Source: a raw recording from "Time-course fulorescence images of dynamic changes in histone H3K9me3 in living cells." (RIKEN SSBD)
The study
The authors use Hismet-HP1aCD, a FRET probe for histone H3 lysine 9 trimethylation (H3K9me3): full-length histone H3 linked to the HP1-alpha chromodomain, between CFP and YFP. The COS-7 set has five short FRAP recordings comparing probe mobility with controls, and two mitosis time-lapses: the probe and its H3K9R mutant, which lacks the site the probe reads.

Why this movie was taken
It is the unmutated-probe time-lapse, following mitosis in a field of living COS-7 nuclei stably expressing the probe. No treatment is recorded. One pseudocolour panel, with no raw channels, colour bar or printed clock. Hue is inferred to be the CFP/YFP ratio (480/535 nm), blue (low) through green and yellow to red and pink (high); higher is taken as more chromodomain binding to H3K9me3. Brightness is probe fluorescence. Colours are not separate stains, single-pixel speckle is noise, and hues cannot be compared with the mutant movie. Dim signal was brightened (gamma 0.75). 279 frames, 5 min apart by the archive, 0 to 23 h 10 min. Scale uncertain: 0.1612 µm per pixel listed, possibly up to twice that.

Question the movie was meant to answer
Does the probe's ratio change as cells pass through mitosis, and if so, when and in which direction?

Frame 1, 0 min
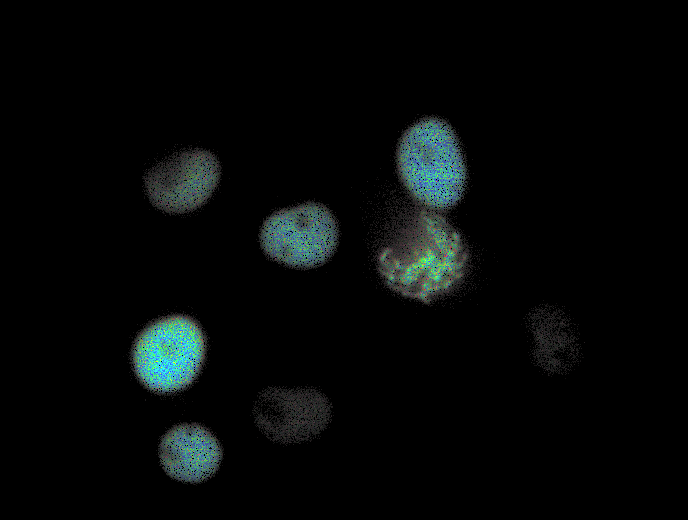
These COS-7 nuclei carry a histone H3 that reports on its own tail. The H3 part is expected to build into nucleosomes, and when lysine 9 is trimethylated the tethered HP1-alpha chromodomain can grip it, changing the geometry between CFP and YFP; a higher ratio is taken as more binding. Mitosis is a real test because the expected direction is unclear. Reports from other cells disagree: one describes H3K9me3 accumulating early in mitosis (PMC13159125), another found it barely detectable then in mouse stem cells (PMC9224986). Aurora B also phosphorylates the neighbouring serine 10, which is known to eject HP1 from chromatin. Chromosome compaction might alter FRET too without any change in methylation, which is why the K9R mutant matters.

Seven nuclei are in interphase, with probe spread through smooth, rounded chromatin and thinner in patches that are probably nucleoli. Their unequal brightness shows that cells express different amounts of probe, and the faintest give no usable ratio. One cell is already in mitosis: its chromatin has condensed into separate threads in a curved, unaligned array, most likely prometaphase, and the probe stays on them, as expected of a nucleosomal histone. Its chromosomes read a higher ratio than most neighbouring nuclei, but without this cell's earlier interphase value, that is not yet a change.

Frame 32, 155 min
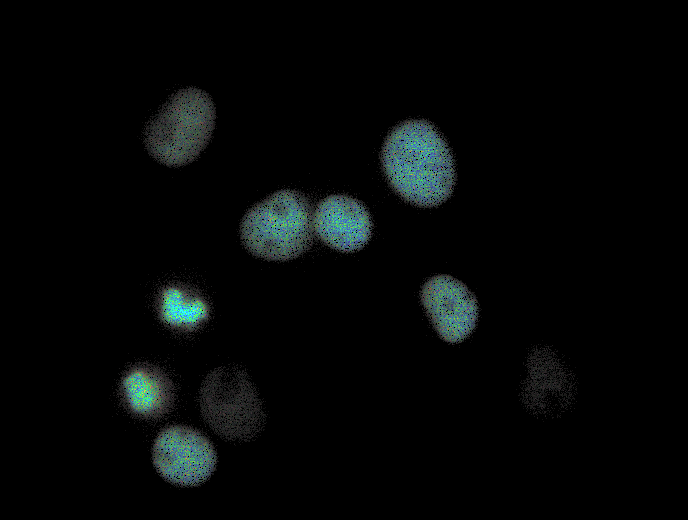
The brightest nucleus gives the first before-and-after reading: its probe ratio surges just before mitosis, drops part of the way as the chromosomes condense, and returns to its starting value only as sisters separate. The ratio is almost level until 70 min, starts up at 75, and is very high from 80 to 90 min while the nucleus is still smooth and rounded, so this is probably late G2 or very early prophase. Neighbouring nuclei do not shift, which argues against a field-wide imaging change. At 95 min the chromatin is breaking into clumps and the ratio has stepped down, yet the plate of about 105 to 135 min keeps roughly half of the rise. The sister sets part at 140 min, and the better-focused one is near the starting value by 150.

The first mitotic cell fits that last fall: its plate stays fairly high to 45 min, and its sets drop as they separate at 50 to 55. A premitotic rise in H3K9me3 binding could explain the surge, and chromodomain ejection by serine 10 phosphorylation the partial loss on condensation. The anaphase fall fits ejection poorly, because in other cells serine 10 is dephosphorylated from then on. The surge precedes visible condensation, so maximal compaction is unlikely to be its cause, but subtler chromatin changes still need the K9R control.

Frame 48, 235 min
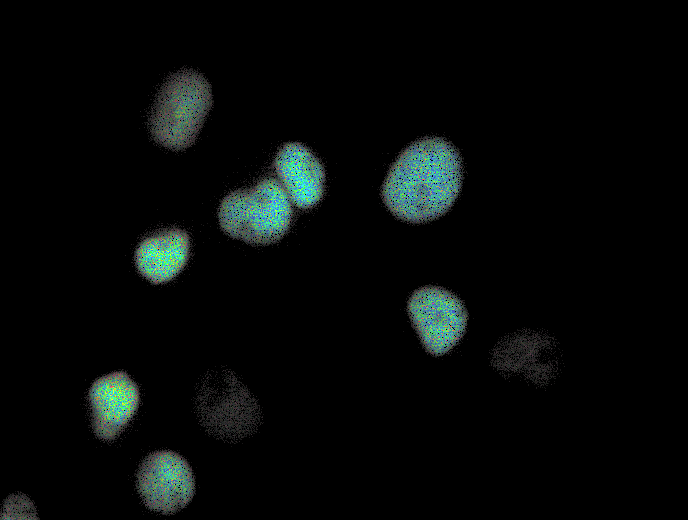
The two daughters of the bright cell are leaving mitosis, and their chromatin is unpacking into interphase nuclei. At 155 min each set is compact, one curved with its hollow facing away from its sister, as telophase chromatin often is around the former pole. Both sets swell, and the hollow has largely filled by about 210 min. The faint haze around them fades over the first half hour or so, probably as reforming nuclei import unbound probe, although flattening of the rounded cells could also remove out-of-focus light.

The probe ratio does not surge again. It drifts slightly upward early on and then stays somewhat above most neighbours, a little higher in one sister. Some interphase nuclei drift similarly, so this is weak evidence for HP1 chromodomain rebinding as serine 10 is dephosphorylated. Large decondensation with so little ratio change does suggest that compaction alone does not set the FRET signal. No other nucleus enters mitosis.

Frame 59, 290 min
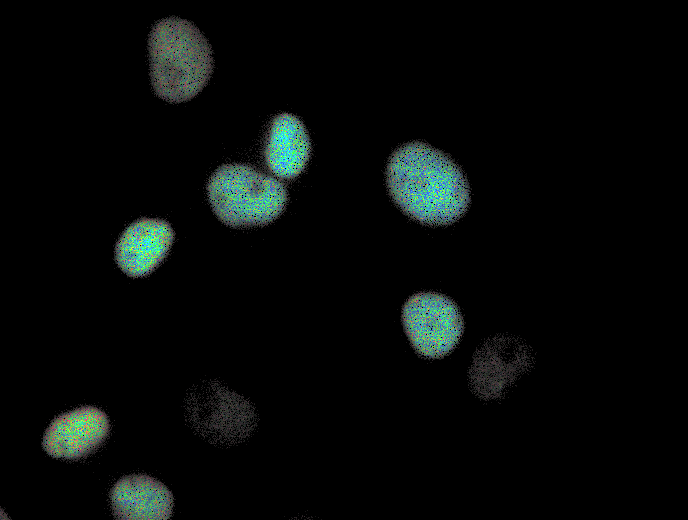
The cells spend this hour in interphase, reshaping and moving their nuclei, and none enters mitosis. The daughters of the bright cell travel further apart, the more distant one toward the field edge. That sister's nucleus draws in a thin, dim tail by about 255 min and becomes a smooth ellipse. One of two touching nuclei also changes from a lobed shape with one brighter half to an even, bean-shaped outline, probably as a folded or thicker region flattens under cytoskeletal forces. Its ratio changes little, so nuclear shape and thickness are not strongly driving the FRET readout here.

The more distant daughter's probe ratio drifts modestly upward, most clearly around 270 to 280 min, while its sister stays nearly level. This could be cell-specific H3K9me3 binding, but dimming or position near the field edge could contribute. The lack of a shared rise gives little support for a common rebinding programme after division, and nothing approaches the premitotic surge.

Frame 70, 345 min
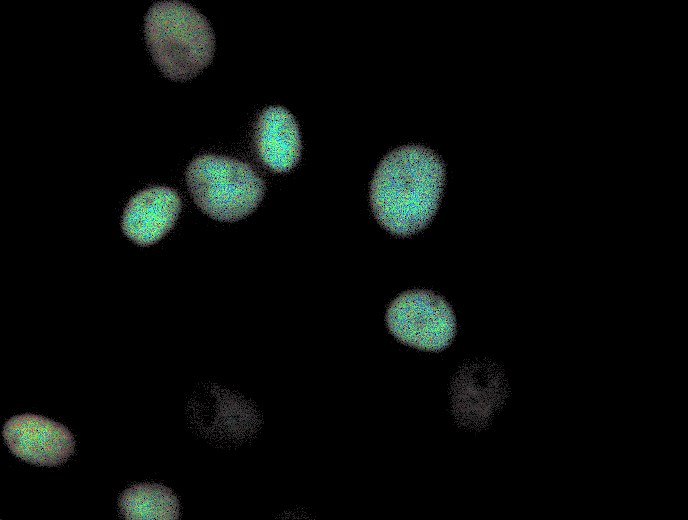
The cells remain in interphase, and forces on their nuclei turn and reshape them without a mitotic entry. The large nucleus swings its long axis from one oblique direction through upright to slightly past it, roughly 60 degrees in 55 min. The texture of its interior, including probe-poor patches that are probably nucleoli, turns with the axis, so this is rotation of the whole nucleus rather than reshaping, probably driven by microtubule motors or actin pulling on its envelope. The bean-shaped nucleus separates from its neighbour by about 310 min and largely loses its indentation by 345 min. Release from contact may have helped, but the notch outlasts the separation by about half an hour, so contact alone was not holding it.

The probe ratio drifts slightly upward in several interphase nuclei, including the large and bean-shaped ones. A small change shared by separate cells fits a slow imaging effect, such as YFP bleaching faster than CFP, at least as well as rising H3K9me3 binding. Earlier modest drifts in the daughters therefore deserve less weight; the abrupt premitotic surge, confined to one cell, does not.

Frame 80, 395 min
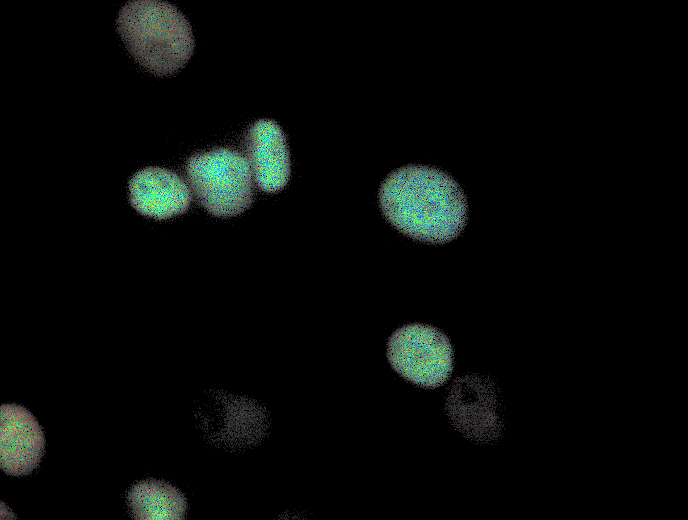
The cells stay in interphase, and mechanical forces, rather than division, keep remodelling their nuclei. The large nucleus continues turning the same way as before. Its long axis passes through horizontal, with the quickest swing around 370 to 380 min, and ends oblique again. A sustained turn in one direction strengthens the case for true rotation, probably driven through cytoskeletal links to the envelope.

Three neighbouring nuclei draw together into a tight row. The middle one develops a flattened, slightly concave side facing its elongated neighbour by about 370 to 385 min, and that neighbour becomes narrower and rod-like by 395 min. Crowding probably squeezes both, although the rod may also be tilting on its side. Elsewhere, a nucleus moves up against a very faint one without obvious indentation.

The rod-like nucleus perhaps reads slightly higher, but none shows a premitotic-type surge. Strong reshaping with so little ratio change again argues against nuclear shape as a major driver of the probe readout.

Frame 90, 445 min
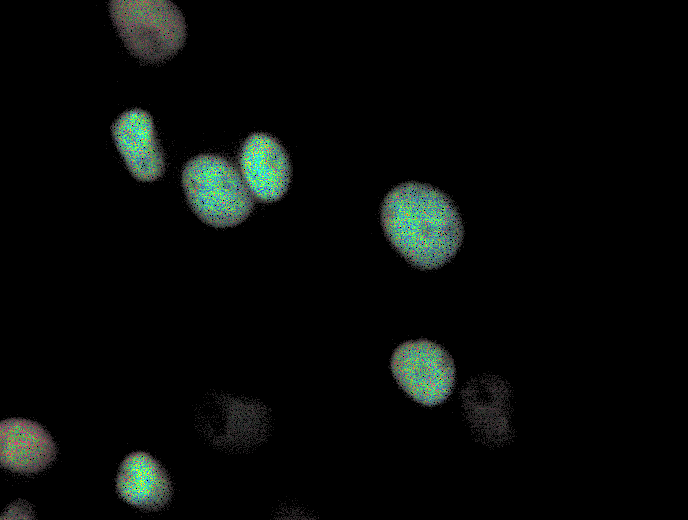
The cells remain in interphase, and their nuclei keep yielding to force and recovering, with no mitotic entry. The rod-like nucleus bends, with one half brighter at 405 to 420 min, then widens into a smooth ellipse by 430 min while still touching its middle neighbour. Over the same period, the nucleus at the other end of the row narrows from nearly round to a slightly bent rod as it pulls away. Crowding, my earlier explanation, therefore looks insufficient; cytoskeletal pulling in moving cells, or nuclei tilting onto their edges, fits better. The middle nucleus loses its flattened side and becomes oval by 445 min.

The large nucleus turns on to about upright by 420 min, then swings back by about 30 degrees at 430 to 435 min. Its interior pattern backs up with the outline, so the rotation itself briefly reverses, as expected if competing motors or cables pull on the same envelope.

The probe ratio shows no surge in either reshaping nucleus, so these deformations do not reproduce the premitotic signal.

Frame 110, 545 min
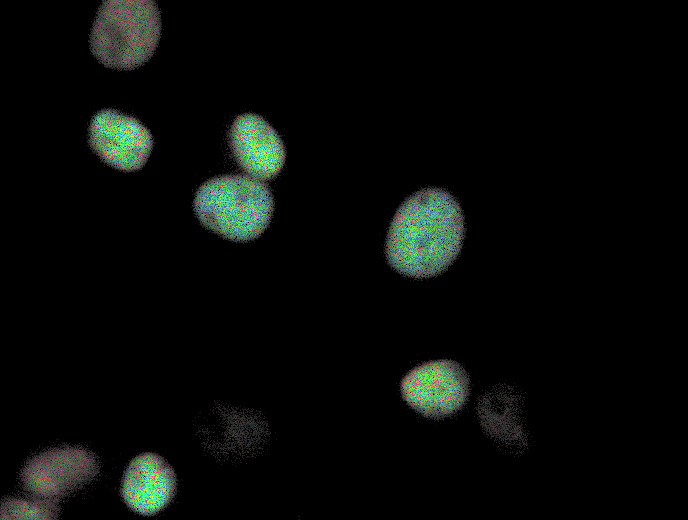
The cells remain in interphase throughout, and the large nucleus spins through a whole turn. From about 450 min it resumes rotating in its earlier direction, and the dark patch inside it, probably a nucleolus, travels all the way round with the long axis and is back near its starting place by 500 min. The spin is fastest around 475 to 495 min, then nearly pauses before creeping on. A full turn carrying an internal landmark rules out reshaping; in other cells microtubule motors acting on the envelope turn nuclei, and that is the likely cause here.

Other nuclei recover from deformation. The bent, rod-like nucleus has one half brighter until about 480 min, becomes an even ellipse by 510 min, then broadens into a blunt, rounded shape by 545 min, which suggests elastic recovery as pulling eases, or a tilted nucleus lying flat again. The middle nucleus widens and shifts around its elongated neighbour, so their contact moves from that neighbour's side to its end.

The probe ratio creeps upward in several nuclei, including the elongated and large ones. This shared, gradual drift again fits an imaging effect as well as rising H3K9me3 binding, and no nucleus shows the abrupt premitotic surge.

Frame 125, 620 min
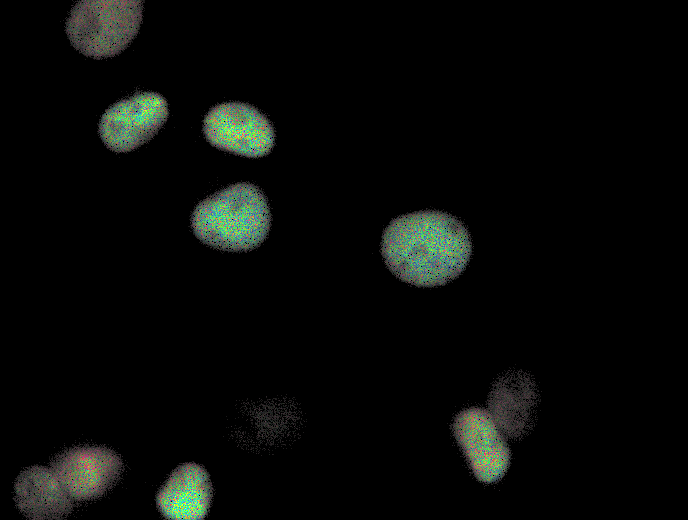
The cells remain in interphase, and forces keep moving and turning their nuclei. The large nucleus makes about another full turn in the same direction as before, slowly at first and fastest from about 595 to 620 min, with its probable nucleolus circling in step. Such persistence over hours suggests a steady torque from the cytoskeleton rather than random buffeting.

A dim nucleus beside the field edge, the bright cell's more distant daughter, shortens from an elongated form and brightens from about 570 min, probably by rounding or thickening. Her ratio does not rise with it: it was a little higher around 530 to 540 min and then stays roughly level. She divided only some eight hours ago, so premitotic H3K9me3 binding would be unlikely this soon.

Elsewhere, the elongated nucleus separates from its middle neighbour by about 580 min, yet the middle one turns more angular by 620 min, so contact is not needed to shape it. Another nucleus narrows to a rod against its very faint neighbour without a clear surge.

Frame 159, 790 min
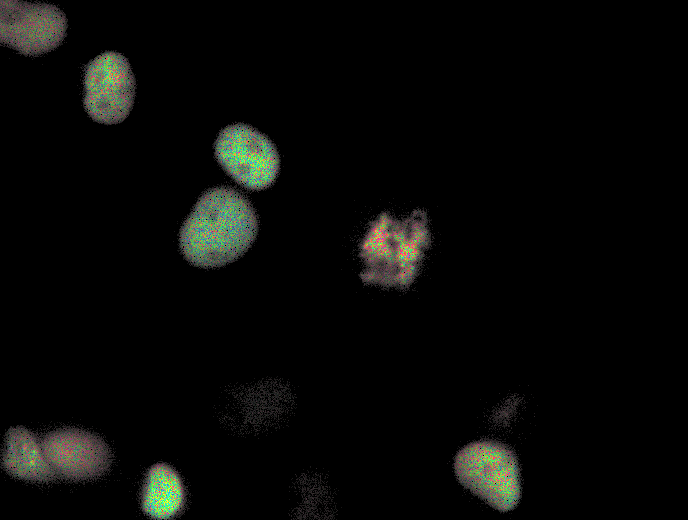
The large nucleus has now entered mitosis, giving a second before-and-after reading of the probe, and it repeats the abrupt premitotic surge. It keeps rotating the same way until about 760 min, when its ratio is only slightly raised. By 765 min, one frame later, the ratio has leapt, and it stays near its maximum to 775 min while the nucleus is still rounded, with a probable nucleolus still visible, so this is again late G2 or early prophase. Other nuclei show no such jump. By 780 min the chromatin is resolving into threads and patches, and by 790 min it is a ragged, unaligned clump of chromosomes, probably prometaphase. The ratio there is a little below the peak but still far above the earlier interphase value.

Two cells thus surge within about 5 to 10 min before visible condensation, as a rapid rise in H3K9me3 binding would do. Condensation comes with a small loss, perhaps through serine 10 phosphorylation or compaction, and most of the rise survives it.

The very faint neighbour of the rod-like nucleus fades into a patchy ring of chromatin, then becomes a small oblique bar by about 770 to 790 min, possibly a metaphase plate, although shrinkage in a dying cell remains possible.

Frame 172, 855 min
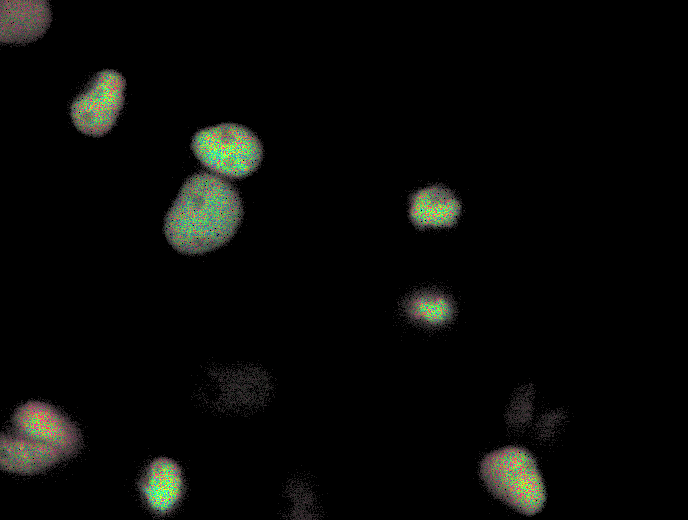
The large cell completes chromosome segregation, and its probe ratio falls as the sisters part. Its chromosomes congress to a plate by 810 to 820 min, still reading high. The sister sets are already separate at 830 min and not yet lower; by 840 to 845 min both are near the interphase values seen before the surge. At 855 min one set is broadening, probably decondensing in telophase.

The first two dividing cells also lost their raised ratio at this step, so all three fall within about 10 min of sister separation. Serine 10 phosphorylation is a poor cause for that: in other cells Aurora B leaves chromosome arms and serine 10 is dephosphorylated from anaphase onward, which should favour chromodomain rebinding. Falling H3K9me3 is one possibility, though other changes in chromatin could also alter FRET. The sets are still compact when their ratio drops, so compaction alone is not holding it high. Neighbouring nuclei show no matching fall.

The very faint cell's bar splits into two bodies by about 805 to 815 min, which then move apart and enlarge. It was therefore dividing, not dying, but is too dim for a reliable ratio.

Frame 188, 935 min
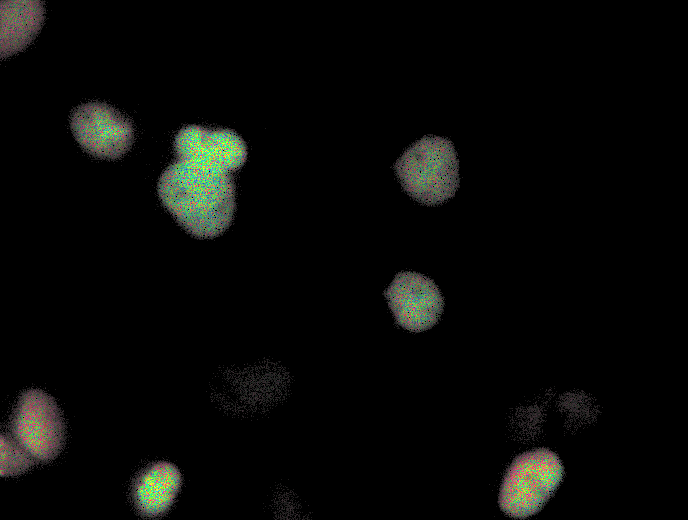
The large cell's two daughters leave mitosis, and their chromatin unpacks into broad, angular interphase nuclei. One sister leads, already spread by 895 to 910 min; the other stays small and hazy until about 880 min, then sharpens and spreads too, but at 935 min her nucleus still covers about a fifth less area. Both dim as they widen, as expected when a similar amount of histone-bound probe spreads over a larger area. Their probe ratio shows no second rise; a small dip near 920 min is shared by other nuclei and passes. This repeats the lack of a surge after the bright cell's division and further weakens the idea of a common HP1 chromodomain rebinding burst at mitotic exit.

Elsewhere, a bent nucleus narrows into a bright arm until about 910 min, then relaxes to an oval by 935 min, probably as cytoskeletal force is released. The thick, bright arm reads no higher than the rest of the nucleus, so thickness is not raising the readout here. One of two touching nuclei becomes deeply lobed and partly overlaps its larger neighbour, without a premitotic-type surge.

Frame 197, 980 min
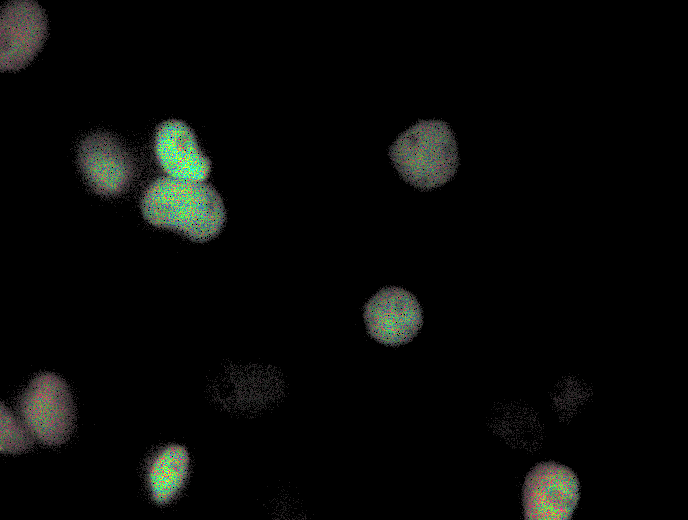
The cells stay in interphase, and the two overlapping nuclei slide apart under mechanical force. By 960 min the lobed nucleus lies beside its larger neighbour instead of over it and has become a notched bean, so its deep lobes were probably a bend or fold exaggerated by the overlap. It then swings its long axis upright between 970 and 980 min, much faster than it separated, while the larger nucleus broadens and gains an indentation on the side away from the contact. Pulling through cytoskeletal links could explain both, since contact alone would not dent the far side.

The lobed nucleus's probe ratio does not surge and perhaps ends slightly lower, so its brightness and deformation do not mimic the premitotic signal. The nearby oval nucleus dims and its edge blurs, probably because it tilts or lifts out of focus; no condensation is visible.

The large cell's daughters lose some of their angularity, one becoming nearly round by 980 min. Their ratio stays low about two hours after anaphase, again giving no sign of delayed HP1 chromodomain rebinding.

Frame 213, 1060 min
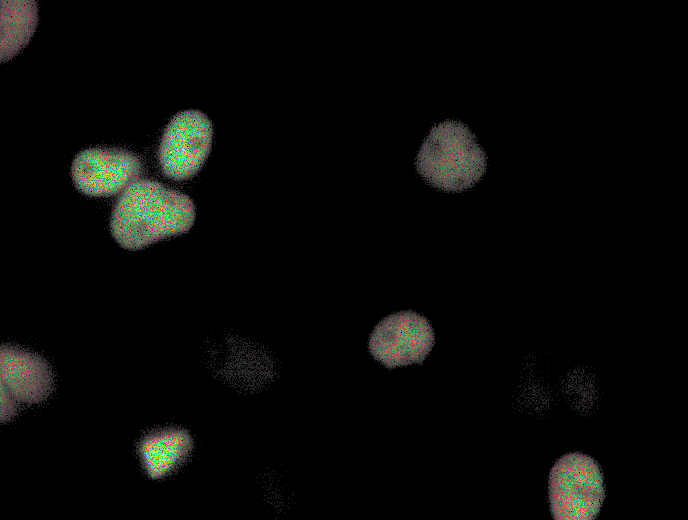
The cells stay in interphase, and their nuclei shift and reshape without condensing. The blurred oval nucleus swings its long axis toward horizontal and touches the larger neighbour. It then sharpens and brightens from about 1020 min, and a dark patch, probably a nucleolus, is clear by 1045 min. This recovery supports tilting or lifting out of focus, rather than probe loss, as the cause of its earlier dimming.

The notched nucleus becomes a smooth oval by about 995 to 1005 min, while still touching its larger neighbour, and separates by 1045 min. Its relaxation therefore did not need release from contact. The larger nucleus's far-side dent becomes shallower as its outline turns roughly triangular, consistent with shifting cytoskeletal pull.

The probe ratio drifts slightly upward in this group and in the rounder daughter of the large cell, but hardly in her sister. A small rise shared by unrelated cells gives little evidence for HP1 chromodomain rebinding after division. The compact nucleus that becomes triangular is bright but reads no higher than the trio, and shows neither a surge nor condensation.

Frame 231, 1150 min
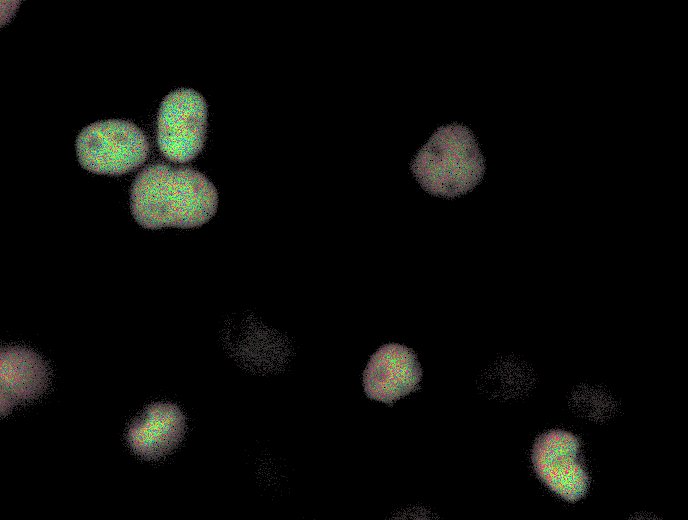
The cells stay in interphase, and shifting forces dent some nuclei while others recover. Within the trio, the larger nucleus fills its far-side dent by about 1105 min, then regains a shallow one by 1150 min, when it also has a notch facing its two neighbours; fluctuating cytoskeletal pull fits this better than permanent folding. The narrow nucleus beside it swings to upright, and the oval one broadens, exposing two probable nucleoli.

Near the lower field edge, an oval nucleus develops a side notch from about 1090 min and becomes a deep bean by 1135 min, with no cell visible in the probe pressing there. Its ratio does not rise as it folds and, if anything, slips slightly, which argues against folding or thickness driving the readout. The large cell's two daughters drift up a little together, though only one of them narrows, so that small rise is not a shape effect either.

The compact triangular nucleus rounds and blurs, keeping a brighter oblique band but no clear chromosomes. The very faint sisters move apart, still too dim for a ratio.

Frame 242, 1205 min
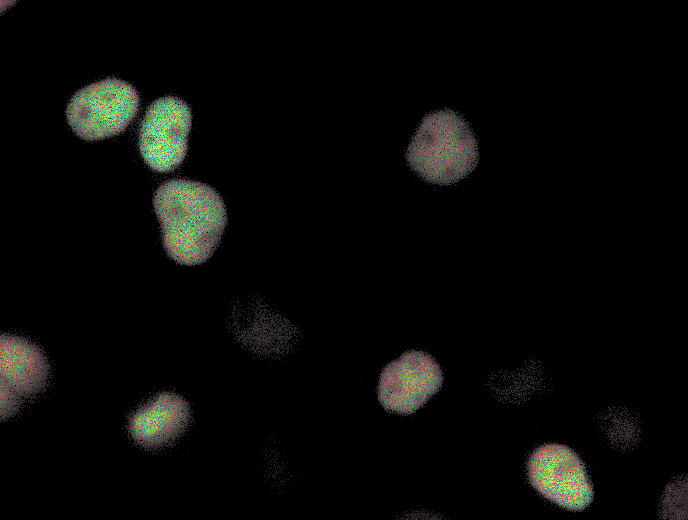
The cells stay in interphase, and the trio's larger nucleus begins to turn. Its dent moves from the side away from its neighbours round to its flank as the long axis swings from near-horizontal to steep, fastest after about 1185 min. Dent and axis turning together favour true rotation, probably through cytoskeletal links as in the large nucleus before its division, although reshaping could still contribute. Its notch facing the neighbours fills early, while it still touches the narrow nucleus; they separate by 1205 min.

The deep bean near the lower field edge mostly fills its notch while its probe ratio stays level, so neither bending nor recovery moves the readout. The probable rounder daughter of the large cell broadens with hardly any ratio change.

The blurred nucleus keeps its oblique band for another 55 min without resolving chromosomes or segregating, unlike the earlier metaphase plates. A tilted or folded interphase nucleus fits better than mitosis. No nucleus shows a premitotic-type surge.

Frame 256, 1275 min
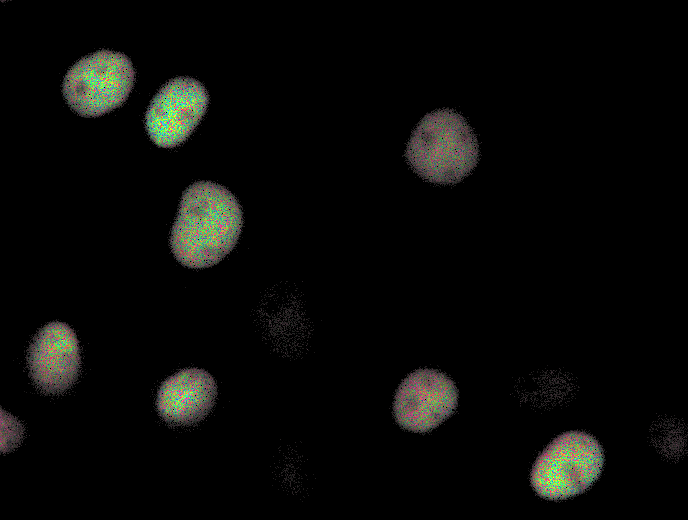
The cells remain in interphase, and mechanical forces keep turning their nuclei while none condenses. The trio's larger nucleus continues its turn until about 1230 min, carrying its shallow flank dent and a probable nucleolus with it, then nearly stops. The nucleus near the lower field edge swings its long axis by roughly a right angle through upright; its probe-poor patch moves round in the same direction, so rotation by cytoskeletal pull is likely, although its smoothing outline may contribute.

The blurred nucleus loses its oblique band and becomes a smoother, sharper-edged oval. Recovery without segregation supports a tilted or folded interphase nucleus. At the opposite field edge, one of two touching nuclei moves inward, narrows to an ellipse and separates by about 1265 min.

The probe ratio shows no sustained rise. Several separate nuclei shift slightly together, reading higher around 1230 min and lower by 1240 min, which fits an imaging fluctuation better than synchronized H3K9me3 binding. These forceful turns again fail to reproduce the premitotic surge.

